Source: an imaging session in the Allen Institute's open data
# Between drops of water: inhibitory neurons in the visual cortex of a mouse that has not yet learned its task

This mouse was supposed to lick whenever a pattern of stripes turned. It hardly ever did, so about every 108 seconds the apparatus gave it a free drop of water. It drank, shuffled about, often walked backwards, and settled into stillness until the next drop. The hour became a repeated experiment in rousing an animal and letting it wind down.

The inhibitory neurons of its primary visual cortex followed that cycle closely. Three quarters of them responded to the water, and the rise usually began before the mouse took a step. A small superficial group did the opposite: it quietened after most drops and returned over half a minute of rest, along with bursts of a 4 Hz rhythm. A second small group, lying deeper, tended to mirror it. The network also treated forward and backward walking differently. Through all this it kept a precise report of a motionless picture, a report that did not fade as the seconds passed.

## The circuit and the experiment

Cortical inhibition comes from several kinds of cell. Other work has shown that parvalbumin (PV) cells restrain the cell bodies of excitatory neurons, and that somatostatin (SST) cells inhibit their dendrites and also other interneurons. VIP cells, common in the upper layers, inhibit SST cells and are inhibited in return. Layer 1 has interneurons of its own. Which of these is active determines where inhibition lands on an excitatory cell.

Here all these classes were targeted with the calcium indicator jGCaMP8s, with nothing to tell them apart. The group names below describe behaviour, and any link to a molecular class is a guess. The session yielded 772 cells in eight planes, 35 to 308 µm deep, each imaged 10.7 times a second, in one four-month-old female. Activity is given as fluorescence above each cell's baseline (ΔF/F, in percent), and changes in it as percentage points.

In this early stage of training a stationary grating stayed on the screen and turned by a right angle after a median of 8.2 seconds, 345 times in all. A lick within about a second earned water, while licking too soon postponed the change. Free water came with the first five changes and then after every ten misses. The mouse earned only 11 rewards from 311 chances, all within about 50 seconds of an earlier drop. It spent 74% of the hour neither moving nor licking.

## Water rouses the network before the mouse steps or drinks

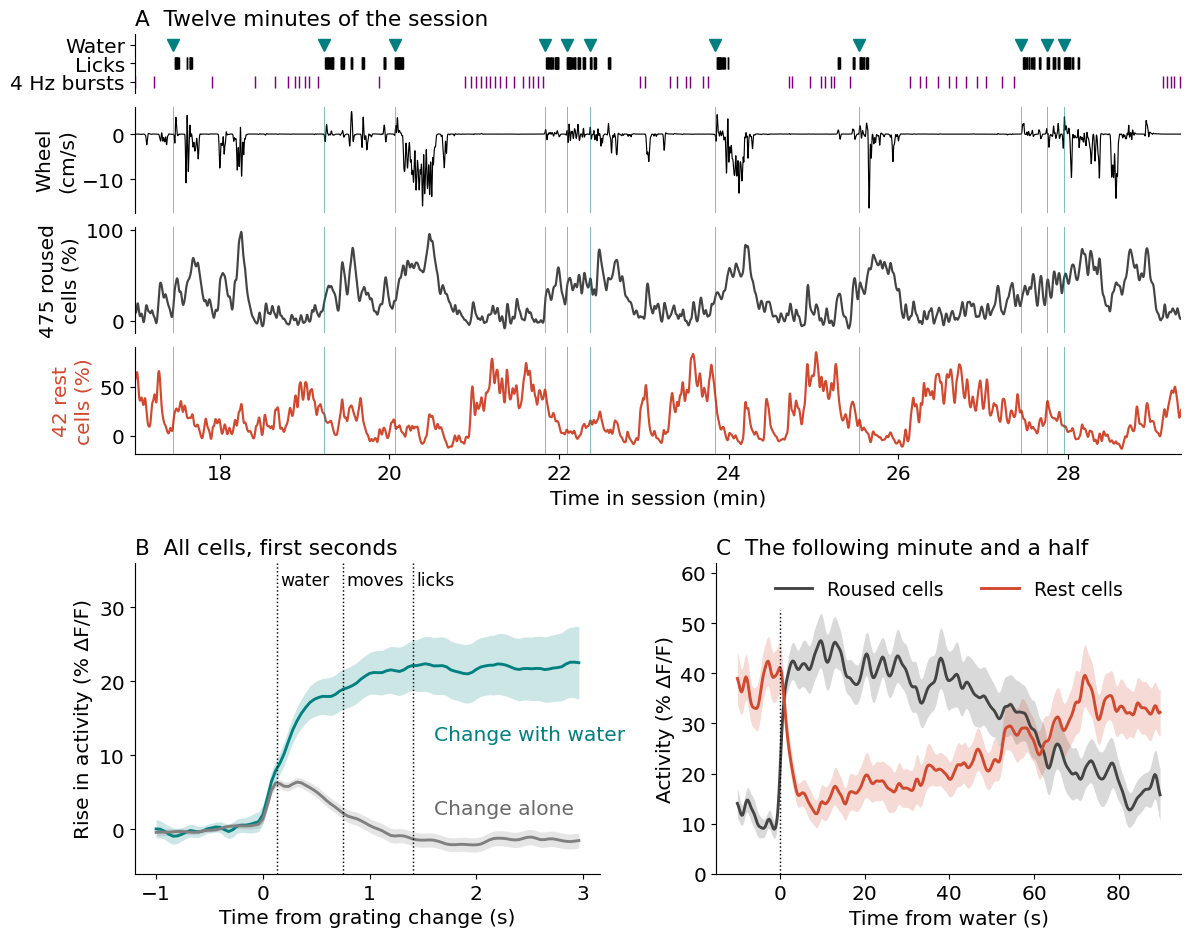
Twenty-four free drops found the mouse at rest. Each came just after a grating change, so changes without water provide the comparison (panel B). The population's response pulled away from the purely visual one about 0.13 seconds after the water was released. The wheel began to turn at a median of 0.62 seconds, and the first lick came at 1.28 seconds. On seven drops the wheel twitched within a quarter of a second, and movements of the face were not measured. The early rise, however, was just as large on the 12 occasions when the mouse was slowest to move.

Between half a second and two seconds after the change, 577 cells (75%) were more active with water than without, and only 16 were less active. The average cell rose by 21 points, whereas the response to a change alone had by then averaged out to zero.

Most cells stayed up. In 475 "roused" cells (62%), activity went from 11% before the drop to 42% in the period 5 to 20 seconds after it, then ebbed over about a minute as the mouse settled (panel C). They made up 89% of cells at 192–227 µm, but about half at 308 µm and only 39% in the top two planes. Movement accompanied part of this plateau, but the cells still averaged 28% during pauses.

The roused cells joined in a fairly repeatable order (rank correlation 0.6 between alternate drops, with the response to the grating change taken out). Those at 268–308 µm typically reached half their peak response to water in about 0.6 seconds, while those at 114–153 µm took 1.3 seconds. Yet roused cells in the top plane were as quick as the deepest, at 0.5 seconds. The slowest cells were also slow to fall when movement stopped, taking 3.4 seconds to halve against 1.2 for the fastest. Some of the order may therefore reflect how each cell handles calcium.

Reward is known to recruit VIP cells across the cortex (Szadai et al., 2022, eLife). The recruitment here is too widespread to be VIP cells alone. Because it precedes drinking, its likely trigger is the sound of the valve or the arrival of the drop, perhaps acting through arousal pathways such as the cholinergic input from the basal forebrain. The session cannot separate alerting from the value of the water.

## A superficial minority returns with rest

Forty-two cells (5%) were turned down by water. These "rest cells" fell from 38% to 15%, completing half the fall in 1.8 seconds. Cells picked in this way from the other drops also fell on 20 of 24 held-out drops. Their raw fluorescence dimmed by 7% while the surrounding mesh of axons and dendrites, the neuropil, brightened by 6%. Thirty-two of the 42 lay in the top 114 µm, which held only 38% of all cells.

Stopping was not enough to bring them back. In rests longer than 40 seconds they averaged 11% between 3 and 10 seconds, and 43% between 25 and 40 seconds, passing the halfway mark at about 15 seconds. The group climbed in all 22 such rests. They are the extreme of a wider pattern: 249 cells climbed during rest, while 197 kept declining.

A motionless mouse thus has no single inhibitory baseline. One set of interneurons gradually hands over to another for tens of seconds after the body has stopped. A slowly fading arousal signal could do this, either by acting on the cells directly or by letting go of the neurons that inhibit them. Interneuron subtypes are known to differ in their preferred brain state, in step with the acetylcholine receptors they express (Bugeon et al., 2022, Nature). In that study, the cells most active in quiet, synchronised states included types of PV and SST cell and a subtype of Lamp5 cell. Lamp5 cells, common near the surface, are one candidate for the rest cells.

## Removing the grating releases a third of the cells

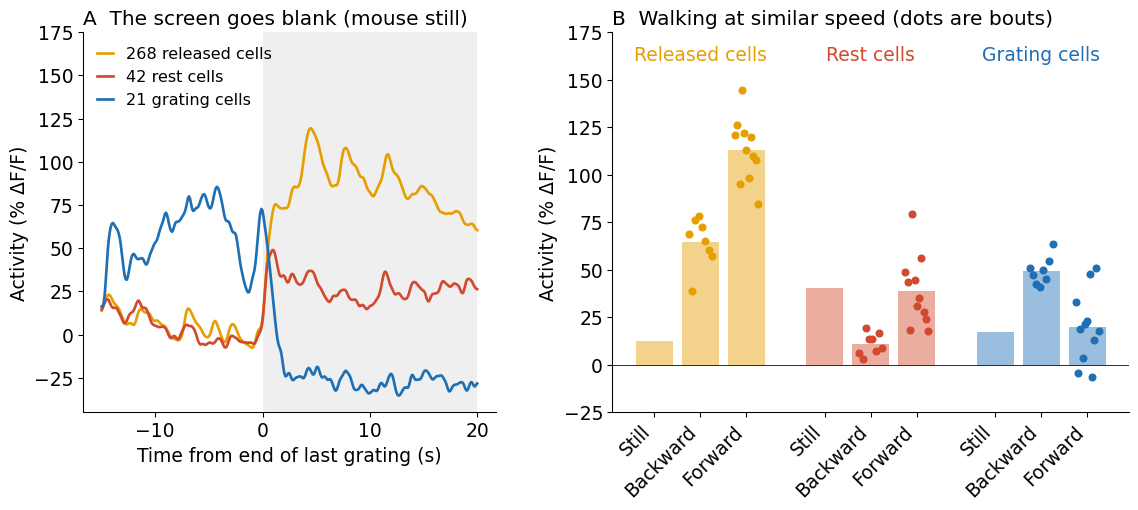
At the end of the session, 28 seconds after the last drop, the grating gave way to a blank screen for 20 seconds, while the mouse sat still without licking (panel A). Mean activity rose from 11% to 49%, and was still 45% in the second half of the blank. This 38-point step exceeded the largest seen at 153 grating changes during comparable stillness, which was 21 points. It was a single event, however, and surprise could have contributed.

A total of 268 "released" cells (35%) rose far beyond their usual fluctuations. They made up 47% of cells in the upper four planes and 19% in the deepest three. The rest cells also rose as a group, though only to 27%, short of their level in a long rest.

Twenty-one cells collapsed instead, from an unusually high 64% above their baseline to 23% below it, losing half of that in about a second. Their raw fluorescence fell by 10% while the neuropil around them rose by 22%. Seventeen of these "grating cells" lay at 192 µm or deeper.

A few ordinary grating changes pushed as many cells down, so the case for this group rests on its behaviour at other times. Throughout the preceding hour these cells had answered grating changes five times more strongly than other cells (21 points against 4). They were also quiet during the blank that opened the session. As the mouse walked backwards then, they averaged 2%, against 51% when it did so in front of a grating.

The pattern resembles a known opposition: high contrast drives SST cells and suppresses VIP cells (Millman et al., 2020, eLife). One guess is that the grating cells are SST cells, and that they helped hold many superficial interneurons below the level they would reach without a pattern. They are unlikely to be the whole brake, since during rest the released cells fluctuated independently of them (correlation −0.03).

## Forward and backward walking are different states

The mouse walked backwards for 260 seconds and forwards for 111, with nearly all the forward walking in the second half of the session. That half offered 11 forward and 8 backward bouts of similar speed, averaging 8.7 and 8.2 cm/s, although the forward bouts held more licking. Mean activity was 16% at rest, 52% going backwards and 79% going forwards (p < 0.001 between directions).

The difference lay mostly near the surface. Cells in the upper four planes reached 92% forwards against 51% backwards, while those in the deepest three reached 61% against 50%. Across all 40 bouts, 363 cells preferred forward walking and 61 backward, after allowing for speed, bout length, licking, grating orientation and time in the session.

The groups defined by water and by the blank screen split here too (panel B). Released cells reached 113% forwards and 65% backwards. Rest cells were low during backward walking (11%), yet as active during forward walking (39%) as during rest itself. They are therefore not simple reporters of low arousal. Grating cells did the reverse, with 49% backwards and 20% forwards, about their resting level, although their difference was significant only once neuropil light was subtracted. Across the whole population, the resemblance between the forward preference and the blank response could have arisen by chance (p = 0.2).

One guess is that any arousal boosts the grating cells, but forward locomotion drives VIP cells hard enough to cancel the boost and free their targets. Backing up may instead be a different act altogether, with its own posture, pupil size and eye position. Either way, speed alone gives an incomplete account of how movement affects these cells.

## Bursts at 4 Hz pull the two groups apart

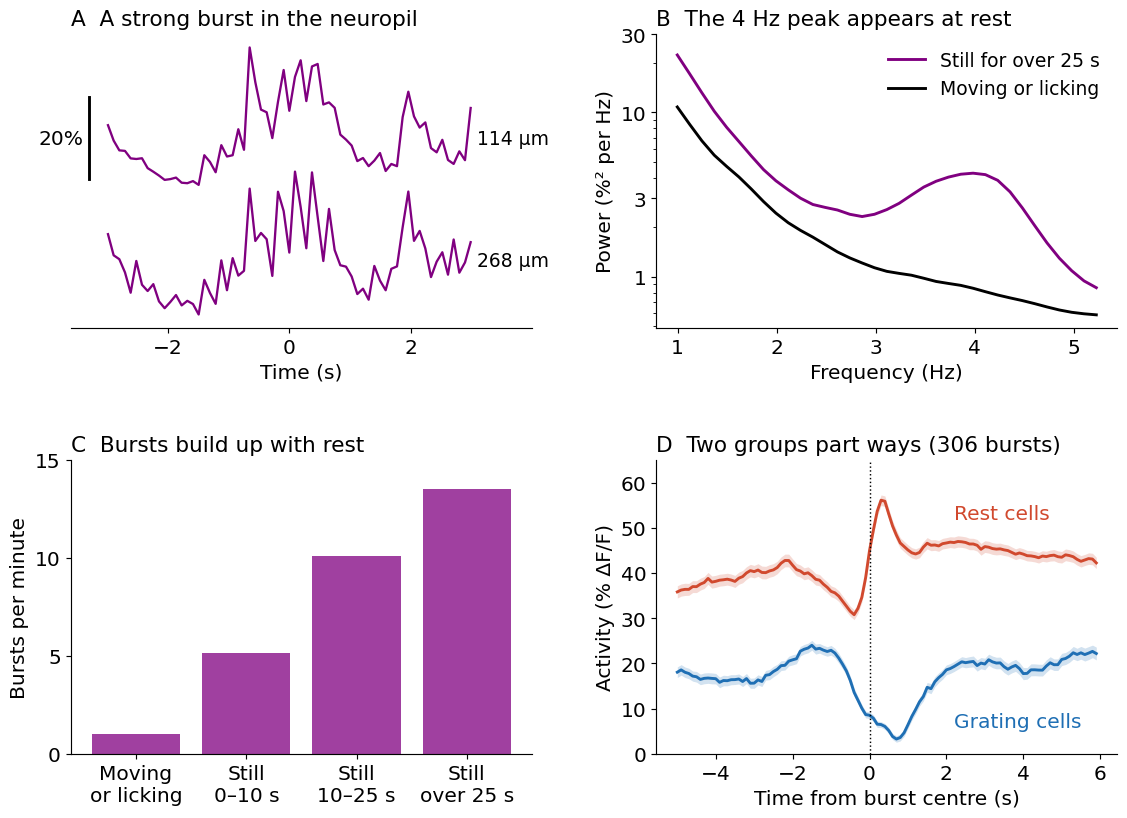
During rest the inhibitory neuropil broke into bursts of a 3.9 Hz rhythm, each lasting about a second and shared by all eight planes (panels A and B). Bursts occurred about once a minute during movement or licking. They came 5 times a minute in the first 10 seconds of stillness, 10 times between 10 and 25 seconds, and 13.5 times after that (panel C). This is much the same schedule on which the rest cells returned.

Brain motion from breathing is an unlikely source. The cycles rose faster than they fell, as calcium signals do, and had the same sign at every cell, whereas motion should brighten some cells and dim others.

As a burst began, the population dipped by a few points, rest cells included. The cells then parted ways. Over 306 bursts, 244 cells rose and 324 fell. At 268 µm, the depth most responsive to the gratings, 76% fell. Grating cells dropped from 20% to 6%, with 19 of the 21 individually suppressed. Rest cells rose from 40% to 50%, with 32 of the 42 individually excited (panel D). Neither group had been chosen for its behaviour in bursts. The opposite signs were present in raw fluorescence and in both halves of the session.

The two groups also tended to alternate throughout rest (correlation −0.46), though this emerged only after their shared neuropil light was removed. They are not a strict seesaw, and bursts are not the only thing driving rest cells. Rest cells still climbed from 6% to 26% in stretches of rest without bursts. Water also excited most grating cells and most released cells together.

Electrical recordings show a prominent 3–6 Hz rhythm in the visual cortex of immobile mice, proposed as a counterpart of the primate alpha rhythm (Senzai et al., 2019, Neuron). It has been tied to the loop between thalamus and cortex (Nestvogel and McCormick, 2022, Neuron). The bursts here are probably that rhythm. If each one interrupts the steady visual drive from the thalamus, grating cells would lose their input. Yet a burst did not act like a brief blank screen. The released cells slipped from 15% to 13%, and a cell's response to the blank said almost nothing about its response to bursts (correlation 0.1).

## A turning grating excites the deep cells and does not wear off

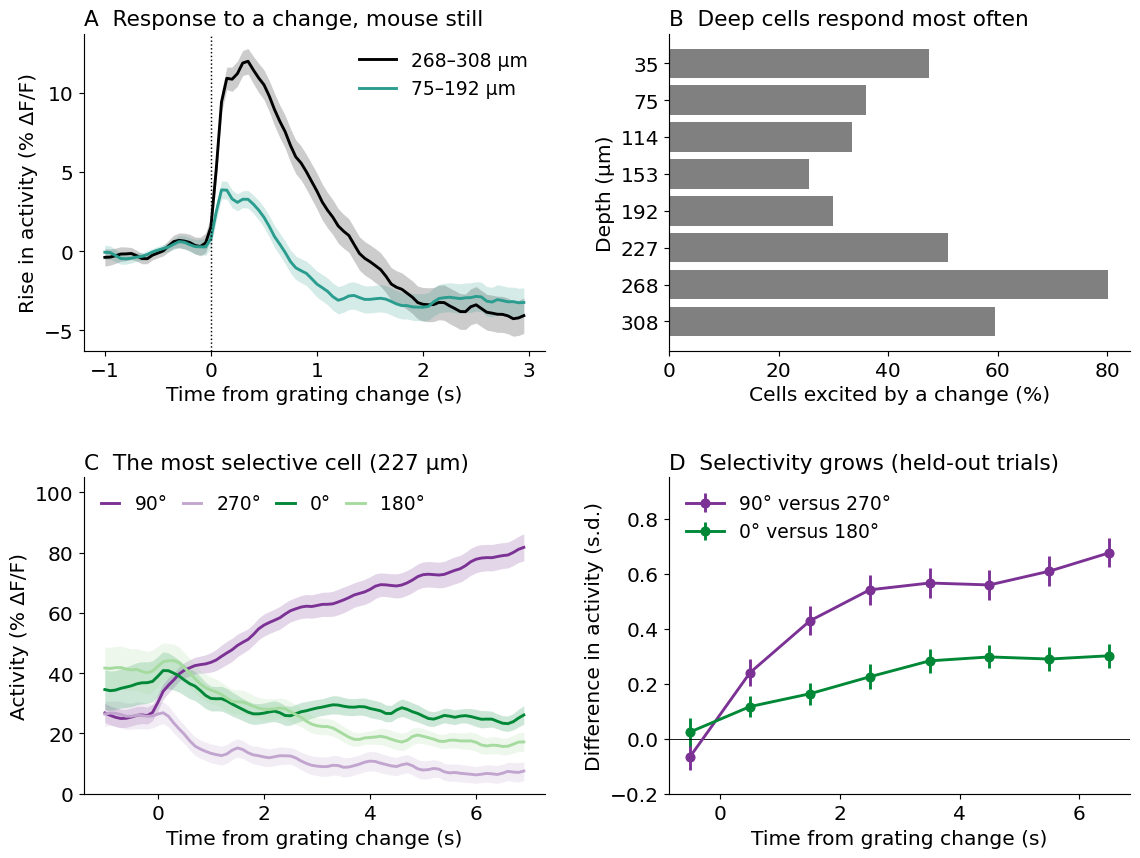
Across 196 unrewarded changes with the mouse still, 353 cells (46%) were briefly excited and 66 (9%) were suppressed. The excited cells peaked at about 0.35 seconds and had fallen to half by 0.9 seconds. At 268–308 µm, 71% of cells were excited, against 31% at 75–192 µm, and the average response was four times larger (9.8 against 2.4 points; panels A and B). The deep planes were the noisiest, so recording quality works against this difference. The top plane was intermediate, at 47%. The deep cells lie closest to layer 4, where thalamic input arrives, which may explain their advantage, as may a different mix of cell classes at that depth.

Hundreds of ignored repetitions did not weaken the response. The excited cells gave 9.7, 10.3 and 12.0 points in successive thirds of the hour, with no significant trend. Nor did the response depend on how long the previous grating had stood. The mouse's failure at the task was therefore not for lack of a change signal in its visual cortex.

## A motionless picture stays distinct

The four gratings formed two pairs. The 0° and 180° gratings shared one orientation, and the 90° and 270° gratings the other. Within a pair, the pictures should differ only in where the light and dark bars fall.

Between 2 and 4.5 seconds after a change, 311 cells preferred the 90°/270° orientation and just 22 preferred the other. More surprisingly for interneurons, which are usually thought to pool many inputs, 270 cells (35%) distinguished the two members of a pair. They included 50% of cells in the deepest three planes and 23% in the top three. Panel C shows the most selective cell, which climbed for seven seconds under one grating and sank under its partner.

The difference built up mostly within three seconds and then held. For the 100 most selective cells, on held-out trials, the gap between responses to 90° and 270° was 0.24 standard deviations of their activity in the first second, 0.43 in the next and 0.68 in the seventh (panel D). For the other pair it grew from 0.12 to 0.30. The population identified which of the four gratings was showing on 85% of held-out trials in the first second, and on 94% at six to seven seconds. It was still right on 38 of 42 trials at 14 to 15 seconds.

Much of the build-up may be the sluggishness of calcium rather than a rise in firing. The gap between 90° and 270° took about 0.6 seconds to reach half its size, and just as long to halve once the grating was replaced. Only the weaker pair built up more slowly than it faded (about 2 seconds against half a second), which leaves room for synapses that strengthen with sustained use.

These cells probably inherit their selectivity from neighbours that all view the same few bars. A small patch of cortex covers a small part of the screen, so pooling locally need not erase the position of light and dark. Consistent with this, the preference between 90° and 270° shifted modestly from one side of the imaged patch to the other. The same local accident could produce the lopsided orientation preference. Small eye movements might sustain the signal by refreshing the image.

## What the session suggests

In this one mouse, the deeper interneurons reported the picture most strongly. The superficial ones depended more on circumstances: how long the animal had rested, which way it walked, and whether there was a pattern at all. One possible link is a small set of mostly deep, grating-driven cells that restrains the rest cells. They fell during the blank screen and the 4 Hz bursts, and were lower in forward than in backward walking. In each case the rest cells went the opposite way. That link rests on correlations, with no measure of the pupil or of the excitatory cells. It predicts that the grating cells will prove to be SST cells, and that silencing them would bring the rest cells back in a freshly roused mouse.

